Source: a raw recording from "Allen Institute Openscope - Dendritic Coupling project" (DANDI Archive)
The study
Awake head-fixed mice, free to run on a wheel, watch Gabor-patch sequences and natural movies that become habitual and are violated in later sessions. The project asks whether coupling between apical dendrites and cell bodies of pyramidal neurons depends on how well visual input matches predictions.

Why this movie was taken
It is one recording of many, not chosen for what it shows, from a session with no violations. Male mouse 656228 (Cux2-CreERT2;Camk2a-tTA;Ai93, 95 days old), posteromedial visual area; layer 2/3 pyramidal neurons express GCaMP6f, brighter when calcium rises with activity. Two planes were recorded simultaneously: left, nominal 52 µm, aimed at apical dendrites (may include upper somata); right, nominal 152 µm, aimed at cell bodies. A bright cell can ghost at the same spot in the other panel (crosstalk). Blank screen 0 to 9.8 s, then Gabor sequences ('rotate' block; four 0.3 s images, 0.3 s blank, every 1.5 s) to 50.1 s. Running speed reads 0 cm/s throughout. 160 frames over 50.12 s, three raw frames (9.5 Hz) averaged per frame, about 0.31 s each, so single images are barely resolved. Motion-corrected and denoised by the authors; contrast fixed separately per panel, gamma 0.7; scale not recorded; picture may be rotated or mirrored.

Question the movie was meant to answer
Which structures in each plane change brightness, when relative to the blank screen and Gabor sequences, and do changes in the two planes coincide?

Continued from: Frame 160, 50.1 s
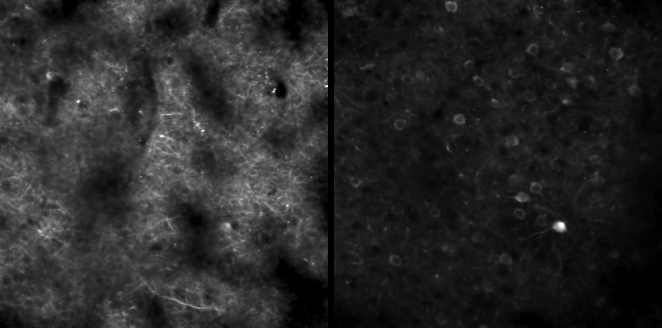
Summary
Layer 2/3 pyramidal neurons integrate inputs near the soma with inputs to their apical tufts. Back-propagating spikes or local dendritic events can raise tuft calcium, which GCaMP6f reports. Here activity was sparse: most somata barely changed, before or during the Gabor sequences.

The brightest neuron burst on the blank screen (7.6 s) and again around 17.3, 27.7, 33.4, 39, 41 and 46.6 s. Beaded branches beside a vessel, probably its tuft, lit strongly at 7.6, 27.7 and 33.4 s. Other vessel-side segments repeatedly flared with a short deep process (0.6, 15.4, 28.1, 33.1, 38.1, 49.2 s and weakly 43.8 s), probably a second neuron's tuft and trunk. A ring-shaped soma fired about eleven times, nearly always with a deep process at the field edge and usually with three distant tuft segments, probably a third arbor. A corner process fired with its own deep companion (for example 10.4, 34.0 and 41.0 s). Many layer 1 dendrites flashed together at 22.7 s, but only some repeated at 24.6 s. Most dendritic transients cleared within about a second, while the brightest soma took several. By 50.1 s the visible network was quiet again.

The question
Partly. A few somata and deep processes, and several tuft groups, changed brightness, and four sets did so together across planes: the brightest soma and dendrites with beaded branches (7.6, 27.7, 33.4 s), the short deep process with vessel-side segments, the ring-shaped soma and edge process with the three segments (for example 17.0, 29.6, 36.0, 43.5 s), and the corner process with its deep companion. Non-matching positions argue against crosstalk; the spot at the brightest soma's shallow position is probably crosstalk, as is the deep streak along the long dendrite. Coupling was not fixed: the 17.3 and 46.6 s bursts lacked a tuft flare, and the long dendrite had no secure partner. Events occurred on the blank screen and at varied sequence phases; no visual locking was detectable, and median soma brightness hardly differed between blank and Gabors. Saturation, averaging and few events leave arbor identity and weak tuning unresolved.

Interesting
1. The brightest neuron's candidate tuft flared only with its three strongest dendritic responses. At 17.3 and 46.6 s the deep dendrites rose about half as much and the tuft stayed dark. At 27.4 s, and from 32.8 s, soma and deep dendrites rose before the tuft did. This suggests a threshold for invasion; in layer 5, low-frequency back-propagating spikes fade toward the tuft whereas high-frequency bursts couple them (PMC6974354). The variation is clear; the pairing is probable. Tracing the arbor, faster unsaturated imaging and manipulating layer 1 inhibition would test it.

2. The ring-shaped soma fits the edge process far better than the long dendrite. All four long-dendrite flares coincided with soma events, but seven soma events had none. A companion recording of the same field shows the same soma and edge process firing together. Yet the edge process sometimes fired without it, so confidence is moderate; single-cell labelling or somatic photostimulation would test it.

3. The brightest soma's calcium outlasted its dendrites': its shallow ghost halved in about 0.7 to 0.9 s, the dendrites in 0.2 to 0.4 s, and the soma stayed bright for seconds. Larger volume, low-rate firing, slow clearance or excess indicator could explain this. Cell-attached recording with calcium imaging would separate spiking from clearance.

